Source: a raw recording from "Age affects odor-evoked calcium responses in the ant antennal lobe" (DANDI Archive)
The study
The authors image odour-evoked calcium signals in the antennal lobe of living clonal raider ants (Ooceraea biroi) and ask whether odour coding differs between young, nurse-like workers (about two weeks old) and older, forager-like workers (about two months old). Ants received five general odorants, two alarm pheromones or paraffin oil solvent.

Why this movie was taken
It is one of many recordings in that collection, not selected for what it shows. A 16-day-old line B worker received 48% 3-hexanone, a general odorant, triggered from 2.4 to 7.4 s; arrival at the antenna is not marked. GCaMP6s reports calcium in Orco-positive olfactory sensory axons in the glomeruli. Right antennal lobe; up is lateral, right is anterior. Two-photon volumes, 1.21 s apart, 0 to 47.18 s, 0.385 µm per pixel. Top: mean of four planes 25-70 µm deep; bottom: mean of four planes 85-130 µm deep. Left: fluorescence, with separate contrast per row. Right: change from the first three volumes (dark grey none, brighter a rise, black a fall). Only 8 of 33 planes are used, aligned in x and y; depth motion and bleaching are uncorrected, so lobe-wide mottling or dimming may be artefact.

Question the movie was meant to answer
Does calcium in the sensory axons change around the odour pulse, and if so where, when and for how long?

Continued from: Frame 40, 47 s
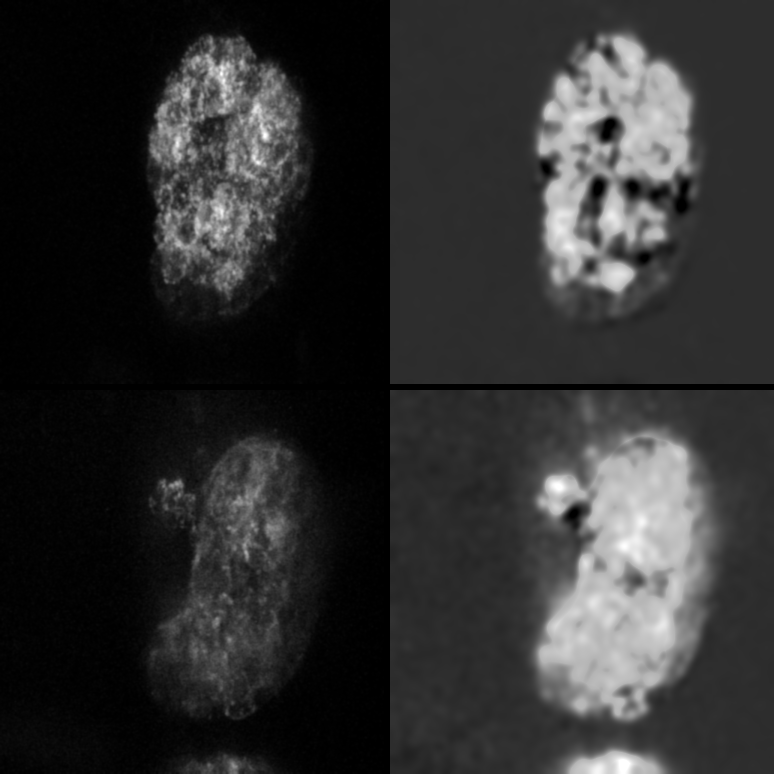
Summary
Odorant receptor neurons in the antenna send axons to antennal-lobe glomeruli, where spikes admit calcium, drive transmitter release and brighten GCaMP6s. The terminals were at rest at 0 s. After the trigger opened at 2.4 s, signal rose between 3.6 and 4.8 s, first in the deeper planes and at the anterolateral edge. By 6 s the deep lobe stood at about 2.6 times rest; the shallower glomeruli followed about a volume later. The response outlasted the trigger's end at 7.4 s, peaking near 12 s in the shallower planes (2.8 times rest) and near 13 s in the deeper ones (5.1 times). It then faded slowly, losing half of the rise by about 32 s. At 47 s the deep planes were still about twice rest and the brightest posterior fibres were back near resting brightness. Lingering odour or firing probably prolonged the signal. The brain shifted slightly near 2 s and then drifted, which altered local pattern, and a late shallow plateau, more than the main time course.

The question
Yes. Calcium in the sensory axons rises with the odour, beginning between 3.6 and 4.8 s, peaking about 12 to 13 s and fading over more than 30 s. It spreads across most of the lobe, strongest in the deeper planes. Displacement cannot explain it: both depths brighten, the deep planes exceed the resting brightness of the shallower ones, and no sudden change of anatomy accompanies the rise. The same ant's other 3-hexanone trial and two other ants given 3-hexanone all show a deep rise in the same volume, whereas this ant's propionic acid trial shows none and loses only about a tenth of its deep fluorescence. Which glomeruli respond, and how far the shallower planes recover, stay uncertain because the baseline came from slightly different anatomy. No solvent trial was compared, and the low spots do not establish inhibition.

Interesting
1. The anatomy in view changes most sharply by the volume at 2.4 s, just as the trigger opens and before the calcium rise, then drifts without returning. A similar step appears in the ant's other 3-hexanone trial but not with propionic acid. It could be a response to the air or odour, or coincidence. I am fairly sure of the movement, unsure of its cause. Compare odour and solvent trials while filming the body, with a calcium-independent marker.

2. Tissue beyond the deep medial edge, probably the left antennal lobe, rises about sevenfold and recovers alongside the right lobe, and hardly changes with propionic acid. Both antennae probably smelled the odour. I am fairly sure of the response, moderately of the identity. Image both lobes in one field, then cover one antenna.

3. The deeper glomeruli respond earlier and several times more strongly, relative to rest, than the shallower ones. They may carry receptors more sensitive to 3-hexanone, or the shallower ones may simply be brighter at rest. Moderate confidence; register all 33 planes in three dimensions and repeat with several concentrations.

